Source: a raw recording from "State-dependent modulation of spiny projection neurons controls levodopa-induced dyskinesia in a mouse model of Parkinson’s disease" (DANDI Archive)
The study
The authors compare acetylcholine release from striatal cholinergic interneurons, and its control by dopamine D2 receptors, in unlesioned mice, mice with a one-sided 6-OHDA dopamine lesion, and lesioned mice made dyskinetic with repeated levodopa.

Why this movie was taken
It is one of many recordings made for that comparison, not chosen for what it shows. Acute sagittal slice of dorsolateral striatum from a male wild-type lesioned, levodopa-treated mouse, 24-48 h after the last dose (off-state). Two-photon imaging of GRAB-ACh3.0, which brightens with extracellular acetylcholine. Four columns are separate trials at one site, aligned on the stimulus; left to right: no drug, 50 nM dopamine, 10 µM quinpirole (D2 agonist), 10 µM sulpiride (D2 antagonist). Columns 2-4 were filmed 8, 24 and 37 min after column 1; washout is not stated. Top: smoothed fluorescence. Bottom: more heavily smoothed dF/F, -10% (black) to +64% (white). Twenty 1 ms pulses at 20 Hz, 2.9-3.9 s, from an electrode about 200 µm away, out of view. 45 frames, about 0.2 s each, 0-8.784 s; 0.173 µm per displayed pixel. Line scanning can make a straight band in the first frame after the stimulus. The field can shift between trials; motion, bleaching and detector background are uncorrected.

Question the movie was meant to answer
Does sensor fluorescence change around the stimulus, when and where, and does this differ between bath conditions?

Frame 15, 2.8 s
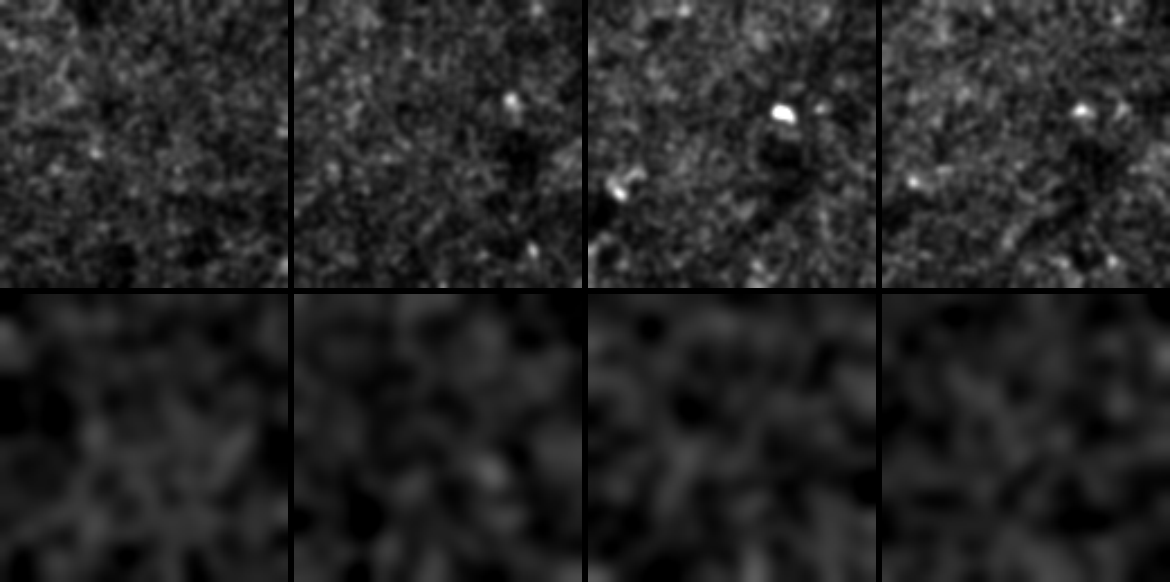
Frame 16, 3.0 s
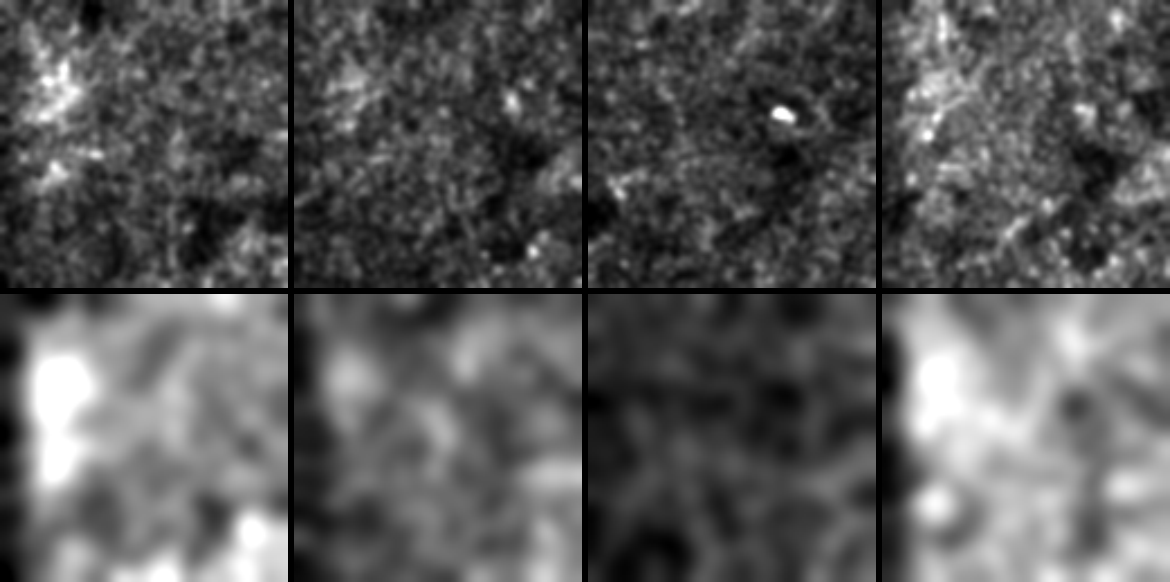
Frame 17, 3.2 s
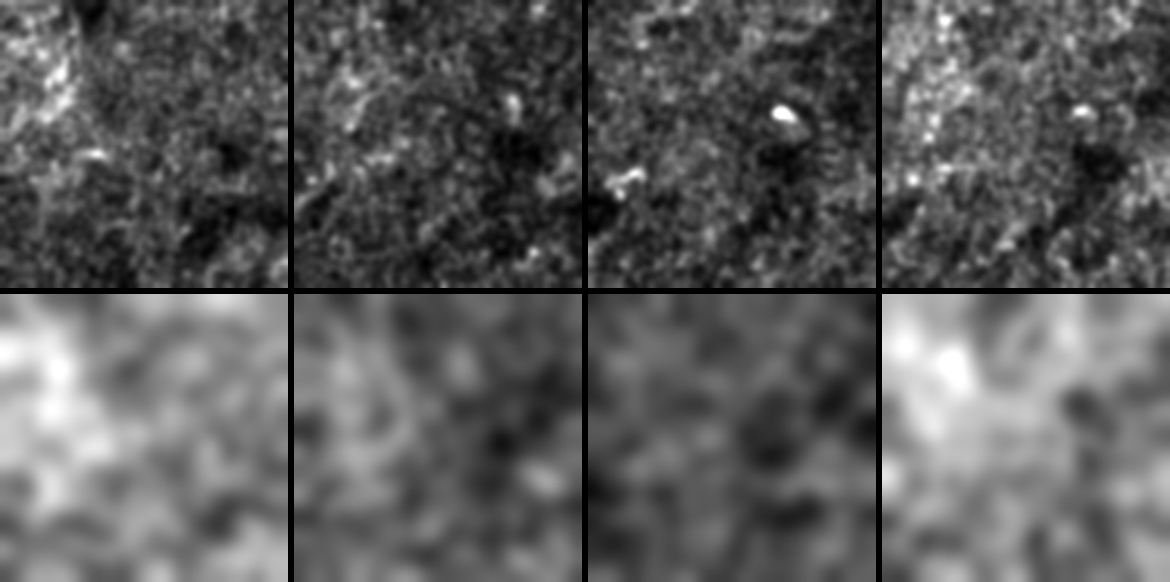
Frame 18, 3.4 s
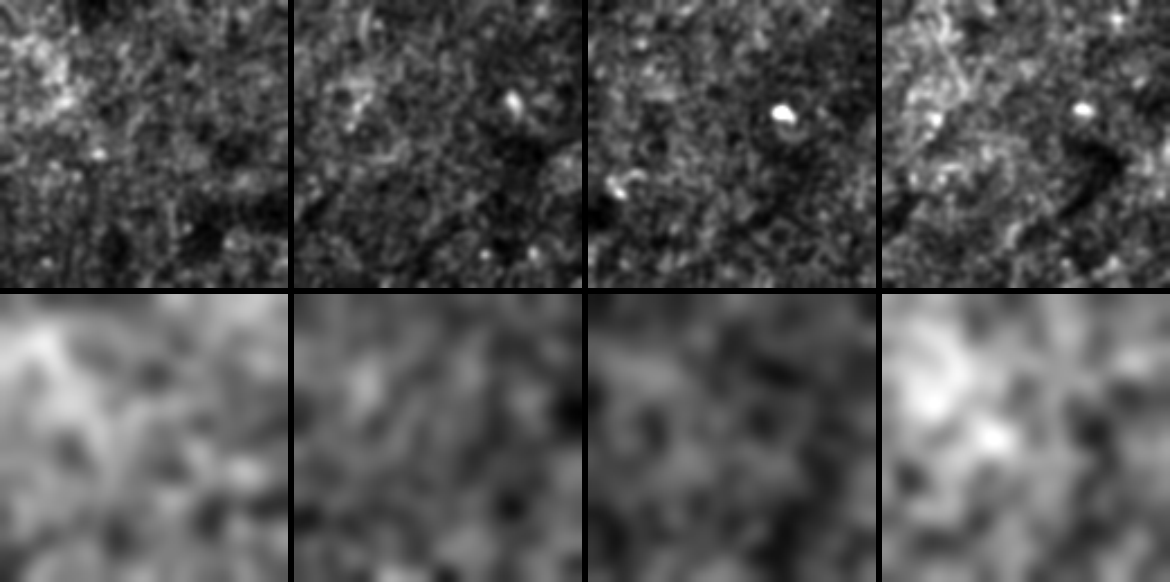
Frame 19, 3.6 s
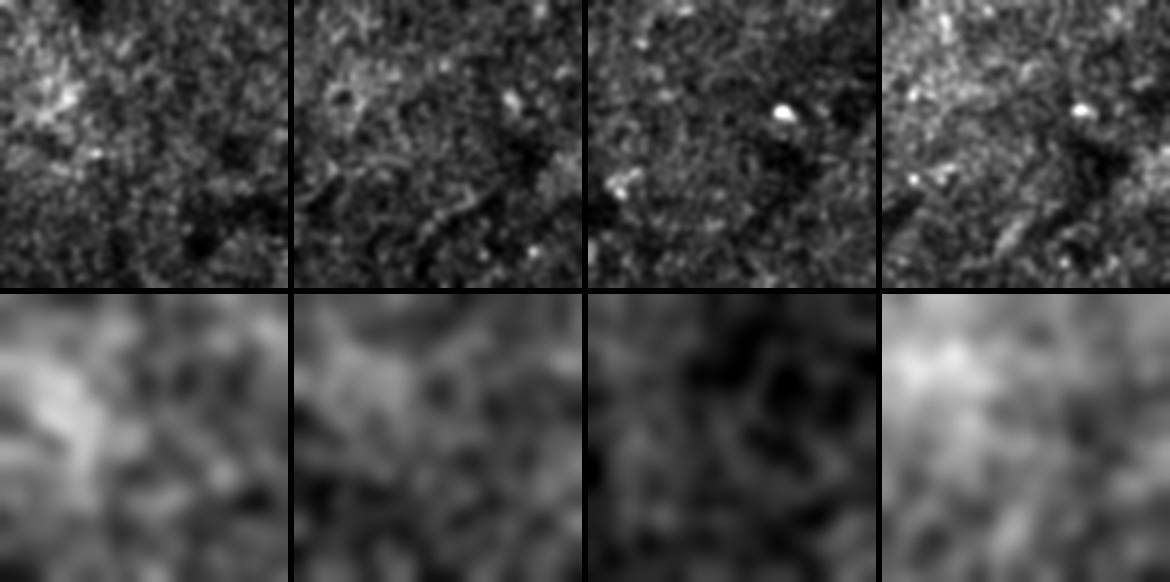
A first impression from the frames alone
Quinpirole nearly abolishes the first-pulse response, then lets it build; no drug and sulpiride start near plateau. Frames: at 3.0 s no drug and sulpiride are already strongly raised right beside the pre-stimulus strip. Dopamine is intermediate. Quinpirole is almost at rest, rises toward the last-scanned edge and reaches about 13% at 3.2 s, while the other trials have stopped growing. Knowledge: low release probability favours facilitation, and D2 receptors can reduce presynaptic calcium entry. Inference: axonal D2 receptors still set initial release probability after lesion and levodopa, so the drug effect is on the shape of the response as well as its size. Drug order was fixed and each condition has one trial.

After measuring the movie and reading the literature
D2 drug removes the burst's fast first response
In five of five burst recordings from mouse striatum, healthy and parkinsonian, a dopamine D2-receptor drug nearly removed the acetylcholine signal after the first shock and left a small signal that built up over later shocks, whereas without the drug the first shock gave most or all of the signal.

Tests that could not be run come first. Nothing in the pixels marks the pulses in quinpirole trials, there is one trial per drug in a fixed order, and there are no paired pulses, calcium changes, muscarinic block or sensor calibration. The mechanism is therefore untested, and the test for facilitation came out against it in four of five movies.

Cholinergic interneurons carry D2 receptors (established knowledge), and the source paper shows that quinpirole shrinks the total evoked acetylcholine signal. Because each frame is scanned over 0.2 s, one frame holds about four 20 Hz pulses side by side, so position reads as time.

What is seen: in the main movie no drug and sulpiride reach about 50 % dF/F within the first-pulse window, while quinpirole shows 3.7 % and reaches 13.9 % frame-wide in the next frame. Dividing that window by the same columns one frame later gives 1.04 no drug, 0.73 dopamine, 1.06 sulpiride and 0.22 quinpirole. Quinpirole is lowest in five of five burst movies: two off-state, one lesion-only, two unlesioned. Scaled-down no-drug and sulpiride traces with added noise never reproduce it. In the single-pulse movie quinpirole leaves no detectable response, one of one. Sulpiride, given last, restores the fast front in five of five.

What it means: a single-pulse signal decays over about 115 ms, so equal pulses must pile up, which predicts a ratio of 0.38. No drug and sulpiride exceed this in five of five movies; quinpirole matches it in four and is below it in one, rec_16137397. Pooled z is -3.6, but -1.9 without that movie and -0.8 if the stimulus were 20 ms later. So the supported effect is loss of front-loading with a much smaller first response; facilitation is not established.

Against my reading: dopamine trials, intermediate in size, are intermediate in shape, and two of three are not clearly above 0.38, so sensor nonlinearity may contribute. It is unlikely to be the whole cause: at nearly equal signal in one site dopamine gives 0.52 and quinpirole -0.19, and weak no-drug regions stay front-loaded. One dopamine onset in rec_16137359 is late.

Could processing create this? Columns are separate trials without averaging; line scanning creates the edge strip, but equally in every trial. Smoothing covers far less than a pulse interval, and a constant detector offset cancels in the ratio (inference). A late stimulus in quinpirole trials alone could, and is unlikely.

Reduced release probability at axons, fewer recruited fibres and less autoinhibition remain open. Both unlesioned movies behave alike, so nothing is specific to levodopa. Nearest is the source paper (PMC12674127), whose fig. S1 may plot bursts; new is the within-burst shape. Randomised line-scan paired pulses would settle it.

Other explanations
1. Summation of equal small responses without facilitation, as the account of the build-up itself (about 65 %). For: fits 4 of 5 quinpirole trials. Against: rec_16137397 (z -4.1), and all five pooled give z -3.6; but without that one movie the pooled z is -1.9, and with a 20 ms later stimulus it is -0.8.
2. True facilitation from low release probability (20 %). For: rec_16137397 stays at baseline until about the second pulse. Against: 1 of 5 movies, one trial, phase unmarked.
3. Sensor saturation or concentration-dependent binding as the whole cause (10 %). Against: at near-equal next-frame signal in one site dopamine (14 %) gives 0.52 and quinpirole (12 %) -0.19; the weaker half of no-drug rows in 397, at 17 % next-frame, still gives 0.65, and in 356, at 11 %, gives 2.07, with halves sorted on a frame not used in the ratio. For: dopamine trials, smaller than no drug, are intermediate, and two of three are not clearly above 0.38 (z 1.5, 1.9, 6.7); no sensor calibration is available.
4. Stimulus late in quinpirole trials (5 %). A 50 ms delay would explain the low first window, but has to occur in 5/5 quinpirole trials only. Cannot be excluded from the pixels.
5. Order, rundown or field shift (3 %). Against: recovery in sulpiride 5/5. Order was never randomised.
6. Fewer fibres recruited or autoreceptor relief rather than direct D2 action on calcium channels: not separable here.

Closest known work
NEAREST, PMC12674127 (source, passages opened): same recordings, D2 suppression of total evoked acetylcholine. Left as new: the first pulse is hit hardest and the response within the burst changes from front-loaded to building.
PMC7547109 (passages opened): quinpirole abolishes polysynaptic inhibition between cholinergic interneurons, ascribed to less acetylcholine release; no D2 effect on acetylcholine within a train in the passages read.
PMC13449880 (passages opened): GRAB-ACh3.0 in striatal slices, 1 versus 5 pulses; relief of short-term depression, but of dopamine release by a cholinesterase inhibitor.
PMC5122907 (passages opened): within-train depression of cholinergic-driven dopamine release, assigned to nicotinic desensitisation.
PMC11976267 (passages opened): acetylcholine suppresses following dopamine release; other transmitter.
PMC11616140 (passages opened): systemic quinpirole lowers striatal acetylcholine signal in 6-OHDA mice; no train shape.
PMC9363114, PMC8878708 (passages opened): cue-evoked dips; a concentration model; not this question.
From memory, unchecked: D2 reduction of N-type calcium current in these cells; presynaptic inhibition relieves depression in general.

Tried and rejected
Facilitation as a general effect: one assumed onset for all movies gave pooled z -3.6; with each movie's own onset z -3.5, but leaving out rec_16137397 gives z -1.9, so it was dropped to 1 of 5.
Electrical artefact at 20 Hz to fix quinpirole phase: inconsistent phases, unusable. Onset fits in quinpirole trials are too noisy (0-58 ms) and the same script stopped before rec_16137359 quinpirole and sulpiride.
Weak/strong row halves under quinpirole scatter widely (-0.29 to 0.59) and one weak half (359 dopamine) gave 1.81 on a 2.2 % denominator, so these are too noisy to interpret alone.
Whole-frame ratios were not used to decide, since a 50 ms late stimulus could mimic them (inference). A paper id guessed from memory was irrelevant. Ten searches found no report of D2 effects on acetylcholine within-train dynamics; the search covers titles and abstracts of open papers only.

